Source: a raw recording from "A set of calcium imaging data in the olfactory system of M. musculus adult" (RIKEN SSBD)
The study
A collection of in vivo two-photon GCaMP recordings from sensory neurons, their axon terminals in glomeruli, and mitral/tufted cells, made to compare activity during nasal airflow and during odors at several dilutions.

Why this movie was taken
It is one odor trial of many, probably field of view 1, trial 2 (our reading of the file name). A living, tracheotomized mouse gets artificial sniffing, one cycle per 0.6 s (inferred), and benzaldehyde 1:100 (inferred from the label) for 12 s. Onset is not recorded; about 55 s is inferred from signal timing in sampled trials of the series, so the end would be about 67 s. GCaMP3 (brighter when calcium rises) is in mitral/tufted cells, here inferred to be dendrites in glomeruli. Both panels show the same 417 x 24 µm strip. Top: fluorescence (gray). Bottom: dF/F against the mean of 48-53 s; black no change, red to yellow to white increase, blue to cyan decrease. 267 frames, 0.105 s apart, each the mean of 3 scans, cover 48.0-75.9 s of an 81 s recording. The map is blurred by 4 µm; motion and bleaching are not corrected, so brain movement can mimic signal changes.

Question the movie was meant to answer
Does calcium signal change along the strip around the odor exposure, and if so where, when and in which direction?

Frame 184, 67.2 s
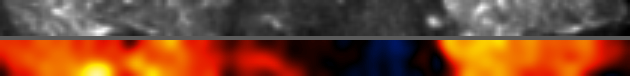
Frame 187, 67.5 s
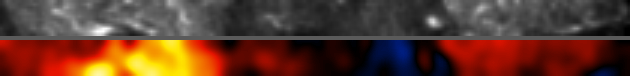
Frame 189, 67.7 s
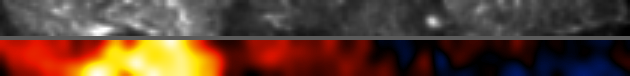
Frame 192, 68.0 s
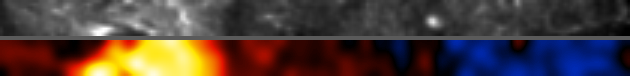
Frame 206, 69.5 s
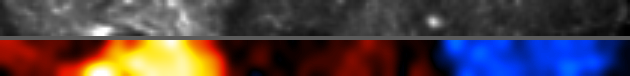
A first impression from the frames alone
One dendritic group reaches its highest calcium as odor drive disappears, then outlasts it by more than 8 s. Seen: at 67.2 s this group is at a trough in its counter-rhythm. By 67.7-68.0 s it is stronger, wider and more filled in than at any odor-time peak, while the far tuft drains to baseline and the outer first tuft falls. It stays near this level to 69.5 s and is still about half of baseline above rest at 75.9 s. Established: calcium clearance and GCaMP3 unbinding should remove most of the signal in about a second, so activity probably continues. Persistent after-odor activity in mitral/tufted cells is known from other work. The unusual part is a gain at the moment neighbors go silent. Inference: release from lateral inhibition may start it, and recurrent glomerular excitation or a sensory off-response may hold it. Disinhibition alone is a poor fit, because the outer first tuft and center fall over the same period.

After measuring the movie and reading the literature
Suppressed odor response jumps when odor stops
In one part of a mouse's smell centre, a single unit dipped with each artificial sniff of benzaldehyde while its neighbours peaked, then brightened above its odor-time peaks when the odor apparently ended and faded only slowly, in 4 of 4 trials; what causes the jump was not tested.

The cause was not tested: there is no sensory-terminal recording, drug block, silencing or valve trace. What follows is one region in one field, seen in 4 of 4 trials.

Several sharply bordered domains of mitral/tufted dendrites respond to benzaldehyde. The outer left domain (A) and far right domain (D) switch on within a sniff and pulse with each cycle. Their neighbour B climbs over two to three seconds and then dips as they peak.

The reported event is real. In the main movie B leaves an ordinary trough at 67.2 s and within half a second exceeds its odor-time peaks, while D drains below rest. It stays near this level to 69.5 s and is still 53% above baseline on the map at 75-76 s, where the excerpt ends. Steps are 0.46-0.54 in 4 of 4 trials, against placebo steps of at most 0.16. Whole-sniff means also exceed the odor maximum in 4 of 4, narrowly in trial 5. Widening is not supported. Frame averaging costs the rhythm only 5%, and neighbours move in opposite directions, so processing, motion or focus are poor explanations.

The clearest clue to mechanism is a change of sign. Before odor, B pulses weakly with A and D; during odor it pulses strongly against them (r -0.81 to -0.95); afterwards the opposition is gone for D and inconsistent for A. This suggests an odor-dependent suppression, renewed each sniff, lying over a longer-lasting drive. When it stops, the drive shows. Coupling to D fitted only on odor frames predicts a rise of about the right size, 0.45-0.69.

That agreement is weaker than it looks. If release stops when D reaches rest, it predicts 0.30-0.40, and something must supply the remainder. Trials with stronger coupling did not have larger steps. D's recovery explains little of B's later decline. A alone predicts too little in 4 of 4. The rise was steeper than any odor cycle in 3 of 4, which leaves room for added OFF excitation. Post-odor dips are also fairly fast. High-dose block of B's own sensory input would produce the same sign change and jump, without any neighbour; B's slow start argues against it. I put release from bulbar suppression at about 50%. The first reader's reason for discounting disinhibition, that A and the centre fall, does not hold.

The nearest paper opened describes slow, outlasting glutamate drive but little lateral suppression. OFF responses are known in juxtaglomerular cells, and decrement responses in mitral/tufted cells. Two persistence papers and the source paper were not read. What remains is a robust case of a known kind: an odor-only phase reversal followed by an offset gain, in one unit.

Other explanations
1. High-dose block in the nose or terminals: each odor pulse silences B's sensory input, which recovers between pulses and at offset; retained odor sustains it. For: 1:100 is strong; it too gives the odor-only sign reversal, dips and jump, and needs no neighbour. Against: B climbs over 2-3 s with no early peak before block. About 27%.
2. Extra OFF excitation added at offset, sensory or bulbar. For: rise steeper than any odor cycle in 3 of 4 trials; clipped release leaves a quarter to a third of the step unexplained. Against: alone it does not explain anti-phase dips. It may add to the main explanation. About 15% as main cause.
3. Late-phase excitation without suppression. For: anti-phase can be a long lag, and positive-lag fits exist. Against: those fits predict a fall at offset. About 4%.
4. Motion, focus, bleaching, averaging or display. Against: opposite-sign domains, 4 of 4 repeats, 5% averaging loss. About 2%.
5. Odor still flowing. Against: A and D collapse together about 12 s after onset in 4 of 4. About 2%; residual odor in the nose is part of rival 1.
The first reader's objection that A and the centre fall does not count against disinhibition, since they are themselves odor-driven. The reader's recurrent excitation is untested.

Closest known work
Nearest opened: PMC8059884 (by search terms), glutamate imaging on mitral/tufted dendrites. Same: slow facilitating rises and prolonged increases that return slowly after offset. Differs: no gain above odor level in the passages read, and it reports little evidence for lateral suppression of mitral/tufted cells, against an inter-glomerular source here. Left as new relative to it: in one unit, the odor-only reversal of sniff phase together with an offset gain above odor level.
PMC3578271 (opened): duration-tracking OFF calcium responses. Differs: transient, juxtaglomerular cells, not an active glomerulus.
PMC6397952 (opened): mitral/tufted responses to concentration decrements. Differs: spike responses to steps; no plateau or anti-phase dips in the passages read.
PMC3610170 (opened): apparent offset responses with sniff bursts. Differs: sniffing is artificial here.
PMC3761593 (odor afterimage): could not be opened; title seen in references of PMC8059884, as was Matsumoto 2009 on persistent mitral discharge. Contents not checked, and either could lie closer.
PMC7073388 (opened): decay times in paired glomeruli, nothing similar in passages read. PMC4219419, PMC8474650, PMC8275716 (opened): no match for the offset terms.

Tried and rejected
Positive-lag models of B on A fit odor frames but predict a fall at offset. A free filter for trial 5 overpredicts (1.46 against 0.51). Fixed zero lag was adopted after lag 0 came out as the best D fit, so the choice is not blind. Combined A+D brackets the observed step in 0 of 4 trials at printed precision, apart from trial 3 at its edge. Claimed earlier and withdrawn: that odor-time falls are ten times faster than after odor (this compared steepest falls with net decline; the matched ratio is about 1.4-1.6), and that step size follows suppression strength (r = -0.57, n = 4). "Wider" rejected. Motion, saturation and averaging rejected. Bulb-wide OFF response rejected because A and D fall in every trial.

